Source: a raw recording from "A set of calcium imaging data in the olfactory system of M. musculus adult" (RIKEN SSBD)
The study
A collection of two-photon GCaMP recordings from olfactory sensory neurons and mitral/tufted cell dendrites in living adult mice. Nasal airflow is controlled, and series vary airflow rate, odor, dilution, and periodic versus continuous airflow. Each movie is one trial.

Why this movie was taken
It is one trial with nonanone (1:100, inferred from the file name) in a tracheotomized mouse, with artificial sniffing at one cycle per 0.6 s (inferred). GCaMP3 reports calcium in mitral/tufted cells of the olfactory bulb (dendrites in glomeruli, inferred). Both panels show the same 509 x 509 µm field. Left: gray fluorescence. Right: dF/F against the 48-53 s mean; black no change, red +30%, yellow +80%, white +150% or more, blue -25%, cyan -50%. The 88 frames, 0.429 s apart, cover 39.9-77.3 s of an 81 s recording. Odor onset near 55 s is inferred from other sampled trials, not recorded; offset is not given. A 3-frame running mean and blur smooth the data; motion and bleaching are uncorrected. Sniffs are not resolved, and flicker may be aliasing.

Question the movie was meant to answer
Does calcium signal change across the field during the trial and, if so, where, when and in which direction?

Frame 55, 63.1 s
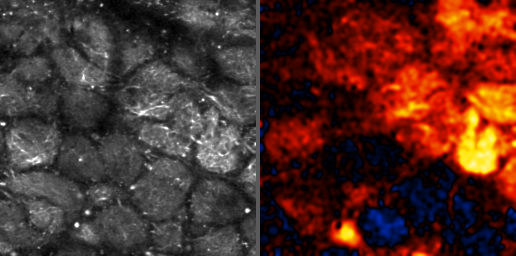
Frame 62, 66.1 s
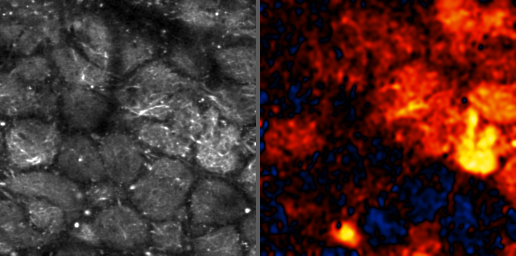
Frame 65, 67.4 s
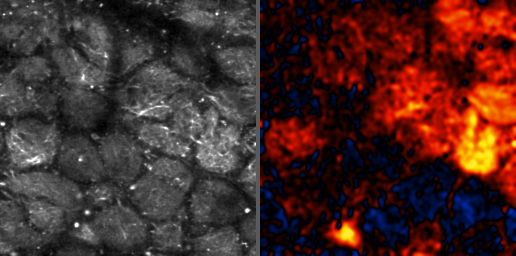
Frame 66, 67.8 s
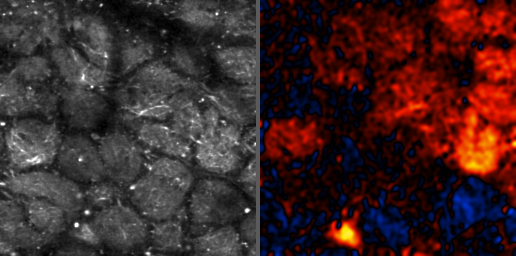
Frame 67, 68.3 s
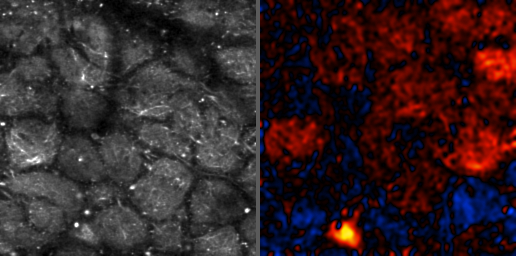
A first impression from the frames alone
Strongly excited glomeruli reverse sign and stay below pre-odor level. Seen: these responders rose by roughly 60% to over 150% at onset. The edge and dark-patch tufts were already slightly low during presumed odor (about -7% at 63.1 s and -6% at 67.4 s). By the end they lie about 10-14% low, while nearby silent glomeruli stay near baseline. The notes report the deepest shortfall in tufts that fluctuated most before odor. Inference: adaptation may have removed the ongoing sensory input that set their resting calcium, so the undershoot would measure lost basal drive. Lingering inhibition, afterhyperpolarisation and activity-dependent bleaching are rivals. It is one trial and the correlation is informal.

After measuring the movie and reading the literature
Some odor-excited glomeruli end below their resting level
In one recording, 6 of 13 hand-outlined mouse olfactory bulb units that a smell had excited ended roughly 7-10% below their resting calcium signal, while 7 silent neighbours stayed within about 2.5%; a blind outlining found fewer (4 of 23), and the cause is untested.

The decisive tests (repeat trials, blanks, sensory-axon imaging, inhibition block) could not be run, so this report can say what happened in one trial but not why.

Mitral/tufted glomeruli usually brighten with odor and then return to rest. Here some went further. The three named by the first reader peaked at about +147, +57 and +67% and ended 8-10% below their pre-odor level. By hand outlining, 6 of 13 responders ended 7-10% low, 4 lay within 3% below rest and 3 stayed positive; six silent ROIs lay between -2.4 and +1.5%. An anatomy-only segmentation weakened this: 4 of 23 responders and 0 of 12 non-responders fell below -5%, and the group difference was not significant (p=0.11 and 0.063). The claim is therefore about a few particular glomeruli, not about excited glomeruli in general.

In those few the fall looks real. Most step down at presumed odor offset; lateral drift is at most 0.65 pixel and correcting it changes little. Fine structure partly recovers after odor while the deficit stays. Averaging and blur could not create it. Against it, ring and dark-patch were already dipping before odor, several bright spots fell 5-9%, and a pre-odor trend, if extrapolated, would explain part of the loss in three. Axial drift is not excluded.

The proposed meaning, lost basal sensory drive, is open. The border glomerulus is below rest during presumed odor and its fluctuation falls to a fifth; ring and dark-patch also quieten, but the other 3 of 6 do not. Depth versus prior fluctuation is not significant in hand outlines (n=13, p=0.33) but is nominally so in blind segments (n=23, rho -0.50, p=0.014), where peak response does almost as well. Blocking the rat olfactory nerve does not lower spontaneous bulb firing, whereas suppressed M/T calcium commonly accompanies reduced glutamate. Inhibition is equally possible: two silent neighbours rise briefly at odor end, and polarity-switching M/T glomeruli have been ascribed to bulbar processing. Bleaching is unlikely, because depth does not follow response integral.

I conclude that the shortfall is probably neural (about 0.8) with undetermined mechanism. Excitation followed by suppression in one glomerulus is known (PMC8474650). What I did not find in the passages read is a glomerulus-specific lowering of resting calcium lasting 8-9 s or more after a long odor. Odor times are inferred, the film stops before recovery, and the source paper, which may plot these traces, could not be read.

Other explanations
1. Lingering GABAergic inhibition (about 0.28). For: silent s2 and s3 rise at offset (+9.7, +5.1% gray), so circuit rebound exists; PMC8474650 ascribes M/T polarity switches to bulbar processing. Against: edge and ring show no recovery in 8-9 s. Not tested.
2. Intrinsic afterhyperpolarisation, extrusion or indicator undershoot (about 0.1). Against: no relation to response integral (hand rho -0.03, p=0.92; blind rho -0.15, p=0.49); for: peak correlates in blind segments (-0.43, p=0.038). Slow decay in the strongest responders could mask it.
3. Activity-dependent bleaching (about 0.04). Against: no scaling with integral; largest integrals end near rest or positive.
4. Focus drift or motion (about 0.06). For: fine-structure correlation with baseline fell (0.979 to 0.954), and some bright spots fell. Against: after motion correction, correlation dips with odor and then partly recovers (silent 0.959 to 0.969; undershooters 0.907 to 0.958) while the shortfall persists; sharpness unchanged; signs mixed between neighbours; step at offset. Axial drift of about a micron is not excluded.
5. Haemodynamic absorption (about 0.05). Interglomerular tissue ends at -2.1%, so a small diffuse loss is possible but not 7-10%. Vessel width not cleanly measurable.
6. Pre-odor decline or a high baseline (chance part about 0.05; also part of the amplitude in small, dark, centre B).
7. Resting brightness: not significant (hand rho -0.20, p=0.52; blind -0.36, p=0.095); not fully excluded.
8. Processing: the 3-frame mean and blur cannot make a 5-s deficit of this size but make frames dependent; baseline choice was varied; un-subtracted detector offset shrinks dF/F; the excerpt stops at 77.3 of 81 s, so recovery is unseen.

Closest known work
Nearest: PMC8474650 (opened, passages): two-photon M/T glomeruli; 438/500 return to baseline after odor; 18/500 switch polarity (slow increase to the first pulse, suppression to later pulses), 2/500 off-activity then suppression, 9/500 suppressed; attributed to bulbar processing. Same: glomerular M/T calcium, excitation then suppression in one glomerulus, neighbours differ. Differs: repeated pulses; no sustained post-odor shortfall in the passages read. Left as new: a shortfall lasting at least 8-9 s after a presumed 13-s odor, in one trial.
PMC8059884 (opened, passages): M/T calcium and glutamate in the same glomerulus; suppression mostly accompanied by reduced glutamate; adaptation of OSN input or loss of external tufted drive proposed. Differs: suppression analysed only to 0.5 s after offset.
PMC3166066 (opened, passages): nerve block does not lower rat bulb spontaneous firing; bears against the basal-sensory-drive reading.
PMC4585128 (opened, passages): 30-s odor habituates later M/T glomerular responses for minutes; the title attributes it to reduced peripheral input; tests evoked response, not resting level.
PMC6597857 (opened, passages): artificial inhalation; phasic suppression of M/T calcium, including by clean air; not post-odor.
PMC3610170, PMC8127944, PMC8275716, PMC11908152, PMC4219419 (opened, passages): no sustained below-baseline signal after excitation in the passages read.

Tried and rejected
Motion correction (no effect; an imposed 0.5 px shift was recovered exactly). Quenching as a general marker (p=0.11). In hand ROIs, undershoot versus pre-odor sd, integral, peak, late response and F0 was not significant among responders; over all 20 ROIs peak is (rho -0.47, p=0.037), and among 16 non-persistent ROIs peak and integral are (-0.80, p below 0.001; -0.67, p=0.004), which mainly contrasts responders with silent ones. Blind watershed: group difference not significant; pre-odor sd and peak nominally significant. Linear-decline extrapolation judged unreliable. First LUT fitted poorly and was replaced. A check failed on a typing error and was rerun as a check. Correction to my first draft: 3 of 13 responders stay positive, not four ('left' peaked at 28% and misses the cut).

